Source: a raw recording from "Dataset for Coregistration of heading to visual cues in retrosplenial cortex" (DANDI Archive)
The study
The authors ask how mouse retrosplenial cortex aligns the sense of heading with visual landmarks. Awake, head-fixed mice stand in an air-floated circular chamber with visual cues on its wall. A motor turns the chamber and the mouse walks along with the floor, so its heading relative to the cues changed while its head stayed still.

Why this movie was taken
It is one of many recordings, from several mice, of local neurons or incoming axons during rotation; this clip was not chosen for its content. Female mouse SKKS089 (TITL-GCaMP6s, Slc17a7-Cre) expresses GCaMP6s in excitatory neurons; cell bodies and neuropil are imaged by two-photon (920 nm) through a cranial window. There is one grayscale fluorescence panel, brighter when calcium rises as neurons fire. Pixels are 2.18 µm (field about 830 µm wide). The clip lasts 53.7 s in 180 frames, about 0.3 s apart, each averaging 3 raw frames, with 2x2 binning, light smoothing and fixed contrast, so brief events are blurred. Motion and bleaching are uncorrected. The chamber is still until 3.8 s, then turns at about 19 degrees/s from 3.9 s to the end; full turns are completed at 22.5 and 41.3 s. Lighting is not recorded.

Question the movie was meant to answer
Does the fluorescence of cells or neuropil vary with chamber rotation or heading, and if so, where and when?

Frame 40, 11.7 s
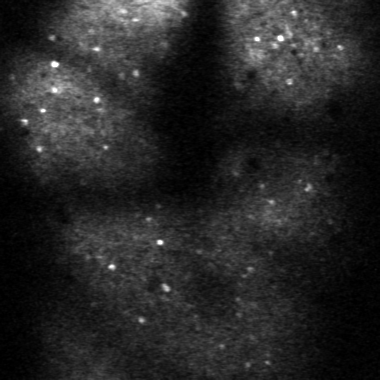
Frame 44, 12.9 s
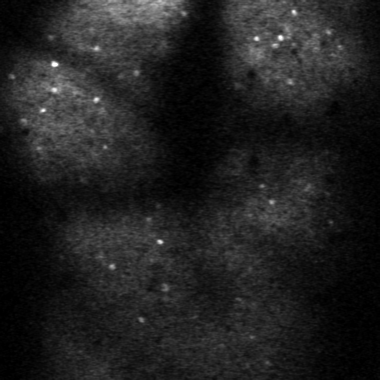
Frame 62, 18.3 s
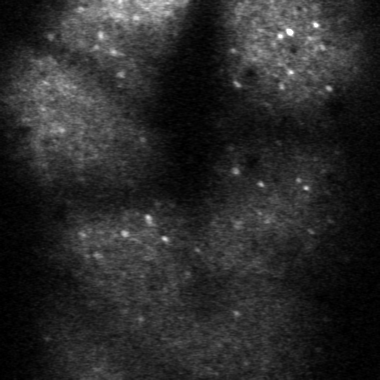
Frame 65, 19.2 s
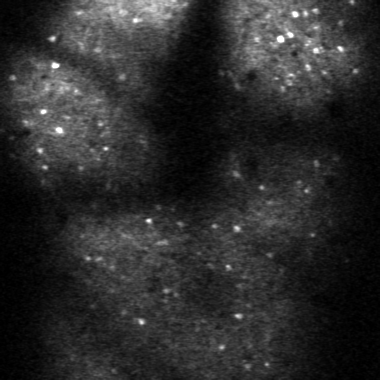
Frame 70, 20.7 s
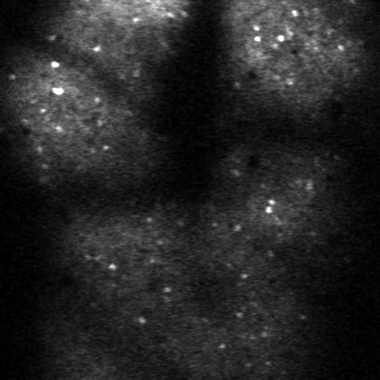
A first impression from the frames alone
Surges seem to recruit one of two recurring ensembles, and two neighbouring somata about 8-10 µm apart take different sides. Seen in frames: in the surges near 11, 44 and 51 s, and the weak one near 38 s, the bright source lies in the outer position of the pair. In the surges near 20 and 31-32 s its bright centre lies about 8-10 µm further in, as a larger or double-lobed spot. A neighbouring soma in the close-ups stays within about 1-2 µm, so sideways tissue shift does not explain the change. A deeper left-hand soma is very bright at 19.2-19.8 and 31.2-32.1 s but faint or absent in the 11, 44 and 51 s surges. From the notes: whole-field patterns correlate at 0.84 (19.5 vs 31.2 s) and 0.78 (44 vs 50.9 s), and the 44 s set resembles the 11 s set. Inference: the shared drive may not be one uniform arousal signal but may select between ensembles, perhaps for two kinds of movement or two inputs. The order (first type, second, second, first, first) does not follow heading. A slightly different resting depth after each jolt is the main alternative.

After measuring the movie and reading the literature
Two surges share an extra cell set
Of five clear activity surges that followed jolts of the brain image, two lit up nearly the same large extra set of retrosplenial cells from their first second, while the other three left that set almost dark and did not form a clear second set of their own.

The proposed pair of alternating ensembles does not hold up. In the left patch, where it was described, the 11, 44 and 51 s surges are no more like one another than like the 19 and 31 s surges (differences -0.02 and -0.09, 28 cells). Over all 105 cells there is a lean of 0.15 by one measure, with an interval that includes zero, and none by the other. Only one or two cells join several short surges and no long one, no more than chance. The two neighbouring somata, real and about 11 µm apart, do not take opposite sides either: at 19 s both are bright, and only at 31 s is the inner one nearly alone.

What remains is one repeatable set. The 19 and 31 s surges recruit 58 cells each, 49 in common (r = 0.81). Twenty-four cells join both and none of the three short surges. If the set is chosen without looking at 31 s, 24 of 29 return there. The deeper soma named by the first reader behaves this way, at 140 and 146 units against 14-16.

I first thought that longer jolts draw in these extra cells. My own tests oppose that. They brighten within two frames of surge onset, as early as the shared cells, while in the short surges they stay near 5 units at the same delay; part of that gap is built in by how they were picked. The 11 s surge follows a jolt of similar size and reaches the same whole-field peak, yet lacks them. So the two events seem to differ in kind or state from the start. A stronger unmeasured drive reaching high-threshold cells remains possible, because cells of short surges often recur in long ones.

Depth was the main technical worry. Texture away from active cells indicates the same plane in all five surges, in the whole field and in the left patch. A shift of a few micrometres would escape, resting position differs slightly at 11 and 51 s, and the pair becomes visible only as the image returns from a jolt.

The jolts are probably the mouse moving, but this is untested, as is what selects the extra set. One other movie of this field shows two similar surges and a differing third, but not the same pair, and few cells match. Four movies cannot test it.

The source passages I read do not report this. Spatially mixed groups tied to walking or whisking are already known across mouse cortex. With two events carrying the set, in a clip of 540 of 7550 raw frames, this is a small lead for the full recording.

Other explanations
(1) One drive of graded strength, with extra cells having a higher threshold: about 18%. For: nesting above. Against: 11 s has equal peak whole-field signal and jolt but not the set; cell (25,121) goes the other way (119, 84, 10 at 11, 19, 31 s); amplitude difference predicts similarity poorly (r=-0.30). 
(2) Two discrete recurring ensembles, as first proposed: about 12%. For: the pearson lean of 0.15 (0.24 outside the left patch, 77 cells) and 0.21 with peak windows. Against: rank measure -0.01, left patch negative, no excess of short-only cells, both neighbours on at 19 s. 
(3) Different resting depth after each jolt: about 7%. Against: static texture loads 0.66-0.76 on the resting image and 0.09-0.16 on the jolt image in all five; in the left patch 0.70-0.78 and 0.04-0.13, with 19 and 31 s at 0.04 and 0.06 and 11 s at 0.06. True jolt frames load 0.68-0.91 on the jolt image. For: rest position differs slightly in xy at 11 and 51 s (up to 0.7 px); surge frames load less on rest than quiet frames do (0.84-0.91); the pair appears only when the image returns (frames 66-67, 105); shifts of a few µm would escape. 
(4) Heading tuning: about 3%. Surges at 31 and 51 s are about 24 degrees apart and at 11 and 31 s about 27, yet r=0.21 for both; fewer than three turns. 
(5) Sideways shift alone: under 1%; both lobes are visible at once.

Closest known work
Nearest opened: PMC11136495 (passages), two-photon imaging across mouse cortex including retrosplenial: one group tied to walking/whisking, another more to whisking, with some members nearby in the same areas; walk-aligned groups persist with online z correction. Same: different, spatially mixed cell groups with movement. Differs: thousands of cells, behaviour measured. Left as new here: only that in retrosplenial cortex on a turning chamber, one cell set joined 2 of 5 jolt-linked surges and not a third of equal peak size. 
PMC7438634 (passages opened): retrosplenial neurons are strongly locomotion-modulated; no surge-by-surge sets in the passages read. 
PMC8376248 (passages opened): recurring ensembles in visual cortex, many stable over weeks; other area, no jolts. 
PMC7318612 (abstract only): z-motion artefacts and correction; bears on the depth rival. 
PMC6525101: not available.

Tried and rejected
My own first explanation, longer jolts recruiting extra cells: rejected by checks (set on at onset; jolt size equal at 11 s). Raw correlations: inflated by tonic cells. All ten 2-3 splits of five surges: {19,31} is first by pearson (0.23) but second by rank (0.09, after {44,51} 0.15), and ten splits cannot give p below 0.1. Noise as the reason for low similarity: rejected, split-half 0.82-0.97. Leaving out any one cell: 0.07 to 0.18 pearson, -0.05 to 0.00 rank. Matching patterns to rec_16005541: uninformative. 
Tests that cannot be run here: animal video, whisking, pupil, a static red label, a z-stack, and the other surges of the full recording. 
Could processing produce it? Three-frame averaging blurs onset order to about 0.3 s; the contrast ceiling clips the inner soma, so its large values are extrapolated; binning and a single plane allow leakage between touching somata (inner reads 28-49 when only the outer is bright) and overlap in depth. None of these turns 5 units into 34 across 24 cells. Excerpting is the serious limit: 540 of 7550 raw frames, hence two long events. A check stopped on a registration argument error; the pair and deep-soma search boxes in a check missed them.

